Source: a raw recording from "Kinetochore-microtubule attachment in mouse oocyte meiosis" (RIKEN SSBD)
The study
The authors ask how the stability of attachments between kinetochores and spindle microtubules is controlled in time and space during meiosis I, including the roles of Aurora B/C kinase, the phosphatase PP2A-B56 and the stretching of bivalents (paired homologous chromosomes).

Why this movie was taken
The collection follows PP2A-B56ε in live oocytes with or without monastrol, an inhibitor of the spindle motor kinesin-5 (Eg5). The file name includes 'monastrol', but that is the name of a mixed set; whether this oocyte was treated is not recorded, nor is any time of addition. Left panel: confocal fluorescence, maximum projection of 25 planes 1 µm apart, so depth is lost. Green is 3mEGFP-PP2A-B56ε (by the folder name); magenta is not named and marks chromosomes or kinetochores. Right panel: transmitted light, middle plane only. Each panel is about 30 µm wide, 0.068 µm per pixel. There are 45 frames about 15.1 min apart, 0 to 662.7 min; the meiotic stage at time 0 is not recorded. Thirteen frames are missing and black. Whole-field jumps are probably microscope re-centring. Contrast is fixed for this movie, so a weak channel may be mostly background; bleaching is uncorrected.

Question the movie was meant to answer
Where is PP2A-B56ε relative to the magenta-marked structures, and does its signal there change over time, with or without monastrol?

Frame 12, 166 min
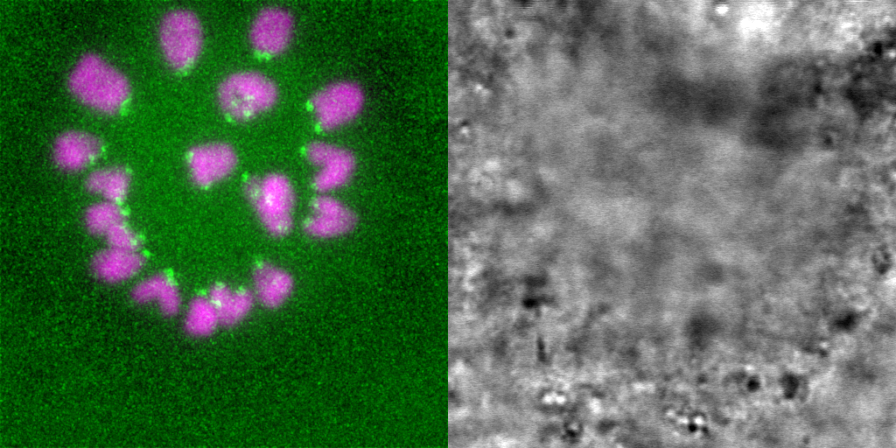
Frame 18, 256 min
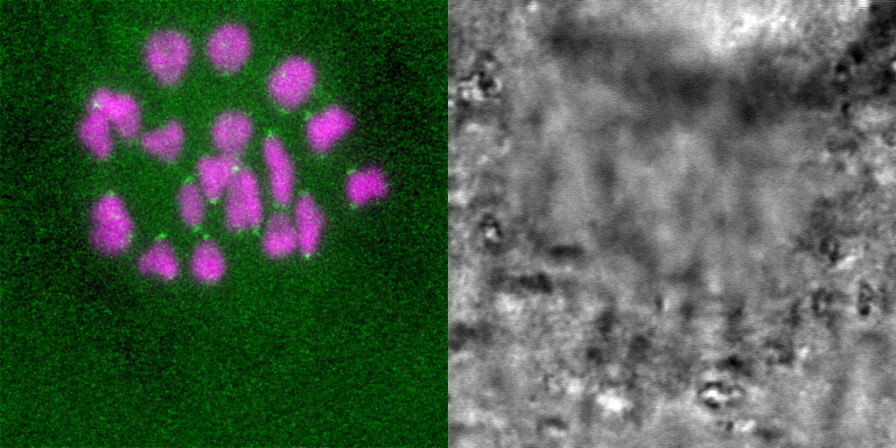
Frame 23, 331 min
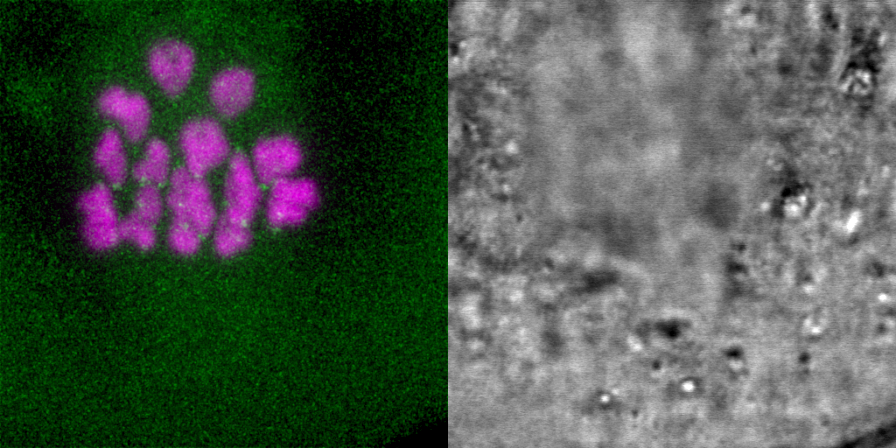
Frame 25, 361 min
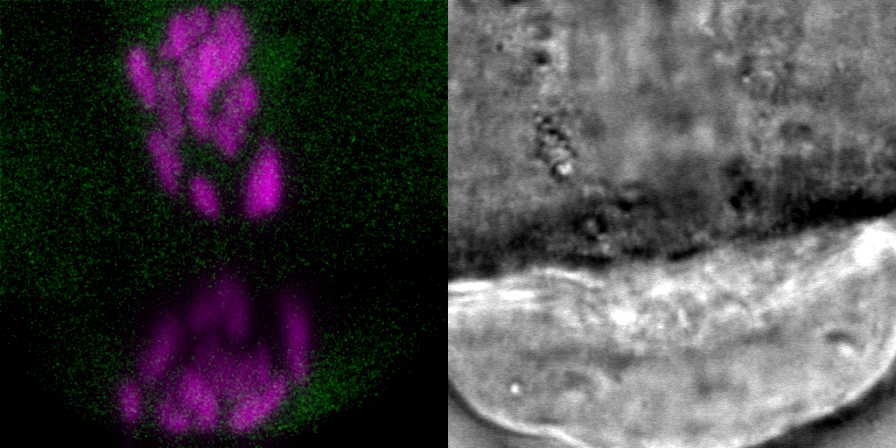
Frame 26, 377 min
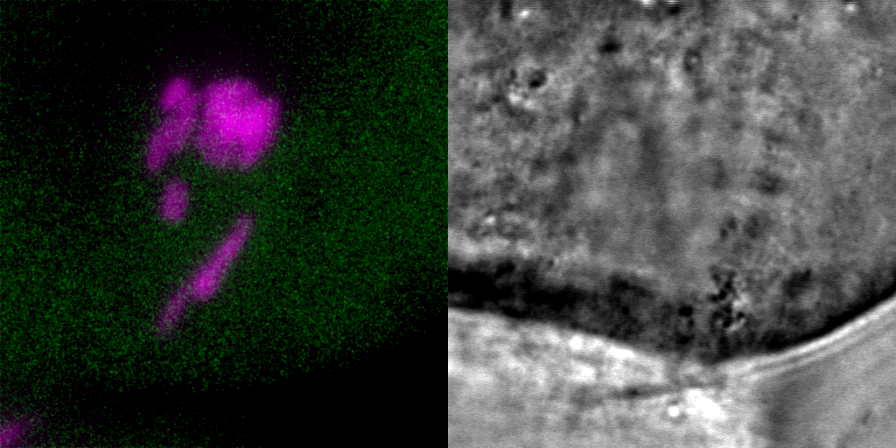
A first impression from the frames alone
The oocyte leaves its compact, unaligned bivalents at one spindle end only, then enters anaphase. From 241 to 331 min about three to five rounded bivalents stay spaced apart at one end of the probable spindle while others stretch along a shared axis or crowd toward the opposite end. The sets then separate along roughly this axis, with the stragglers at the end away from the polar body. By 361 min homologs have separated, although no plate was visible at 331 min. Inference: one half of the spindle may have kept a monopolar-like organisation, or the two poles matured at different rates, and the checkpoint was satisfied or bypassed despite this. Known: the oocyte checkpoint can tolerate a few misaligned bivalents. A one-sided group would be more informative than random misalignment. Last-minute alignment could hide between 331 and 361 min.

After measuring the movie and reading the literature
Rounded chromosome pairs at one side before division
In 2 of 4 mouse egg cells, a few rounded chromosome pairs sat apart on the egg side of the group until shortly before division, but flattened images cannot show whether they were really out of line or at the edge of a tilted plate.

In mouse oocytes bivalents first surround a ball of microtubules; the spindle then becomes bipolar, stretches them and gathers them at its equator (established knowledge). The first reader saw rounded bivalents left at one side while central ones stretched, and proposed a lagging half-spindle with the checkpoint satisfied or bypassed.

The deciding test, each bivalent's position in 3D, cannot be run on a maximum projection. Poles, microtubules and checkpoint proteins are unmarked, and one frame is missing between 331 and 361 min. Cause and mechanism are therefore untested.

What is seen: in 7 of 7 frames from 241 to 331 min the main oocyte has about two to four rounded bivalents at the top, on the egg side. By 361 min two sets have separated and a polar-body cleft is visible. L6 repeats this with one or two; L4 and L8 do not show it just before anaphase. That makes 2 of 4 oocytes.

The 'one end only' claim is weaker. Compact bivalents also lie at the flanks and in the lowest row, and elongation does not vary significantly with vertical position in 0 of 4 frames tested, with imperfect segmentation. The skew (-0.51, and -0.61 in L6) is inside the chance range of about +/-0.65 for 20 points on a tilted disc. The group was still contracting, so alignment just before anaphase is not excluded.

An oblique plate is the leading reading, at about 50%. L4, seen close to edge-on, has an along/across ratio of 0.48; L6, main and L8 have 0.72, 0.87 and 0.90, and the one-sided group occurs only among these broader projections. A rim of compact bivalents around stretched inner ones agrees with PMC12457643, which states that inner bivalents stretch first. But evidence also goes against it. Stretched bivalents are not foreshortened compared with L4 (median 4.2 against 3.6 um). The 55 degrees needed by tilt alone sits badly with the 25 um stack. Depth cues disagree, and the breadth of the separated sets does not discriminate. A mixture of moderate tilt and real, unfinished alignment is more credible than tilt alone. True egg-side misalignment resolved in the unseen interval (about 30%) or carried into anaphase (about 15%) remains open.

Even then, tolerance of a few misaligned bivalents is already stated in PMC3898714. A monopolar-like half-spindle has no positive evidence here. The source paper, probably Yoshida et al. 2015, was not available beyond its abstract. What could be new is only an egg-side preference, from 2 of 4 oocytes and within chance; the archived z stacks would decide.

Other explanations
1. A few bivalents truly off the equator on the egg side at 331 min, aligning within the unseen interval: about 30%. For: contraction continues, the gap is there, the foreshortening test disfavours steep tilt, L6 has a similar outlier. Against: skew within the chance range of a tilted disc in both oocytes.
2. Anaphase with bivalents still off the equator (checkpoint tolerance): about 15%. For: tolerance of a few misaligned bivalents is established (PMC3898714); in L6 one separated chromosome sits toward the egg side where the outlier was (by eye); main has an elongated chromosome and thread between the sets at 377-407 min. Against: neither can be traced to a top bivalent; no checkpoint marker.
3. A lasting monopolar-like half-spindle or unequal pole maturation: about 5%. Untested, no pole marker. Against: haze and clear zone extend on both sides of the chromosomes, and the brighter haze is above in most main frames but below in L6 although both have outliers at the top.
4. Monastrol or washout: not testable; treatment is unrecorded. All four oocytes separate their chromosomes.

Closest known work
Nearest, opened at passages: PMC12457643, Kif11-haploinsufficient mouse oocytes. Same - stretched inner and compact outer bivalents at the equator; it states that inner ones stretch earlier in oocytes (citing Takenouchi 2024, not found openly). Differs - genetic KIF11 reduction, 3D analysis, inner/outer rather than one end.
PMC3898714 (opened at passages): same - states that meiosis I is unaffected by rare misaligned bivalents. Differs - cohesin cleavage study, no sidedness.
PMC3220673 (opened at a passage): a single bivalent can sustain the checkpoint in oocyte halves; no sidedness.
PMC7253481 (opened at passages): used only to identify the source paper.
PMC4507009 (opened): passage returned was not relevant.
PMC6063951 (not opened, seen): cortex/centre spindle asymmetry and meiotic drive; not misaligned bivalents.
Left as new: only the possible egg-side preference, seen in 2 of 4 oocytes and not established.

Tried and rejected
Foreshortening of slender bivalents: against steep tilt. Spread of separated sets: does not discriminate. Magenta brightness and sharpness by quarter: no pre-anaphase depth gradient. Binned sharpness in frame 25: no clean gradient. Object brightness against vertical position: rho -0.24 to 0.38, none significant. Aspect against radius: zero or negative in all 8 frames (-0.00 to -0.57), significant only in L6 frame 18 (p 0.011). Green spots per third of the axis: rejected, 78-111 detections per main frame and up to 209 in L6, mostly noise. Chromosome counts per product: not possible, they overlap and leave the field.

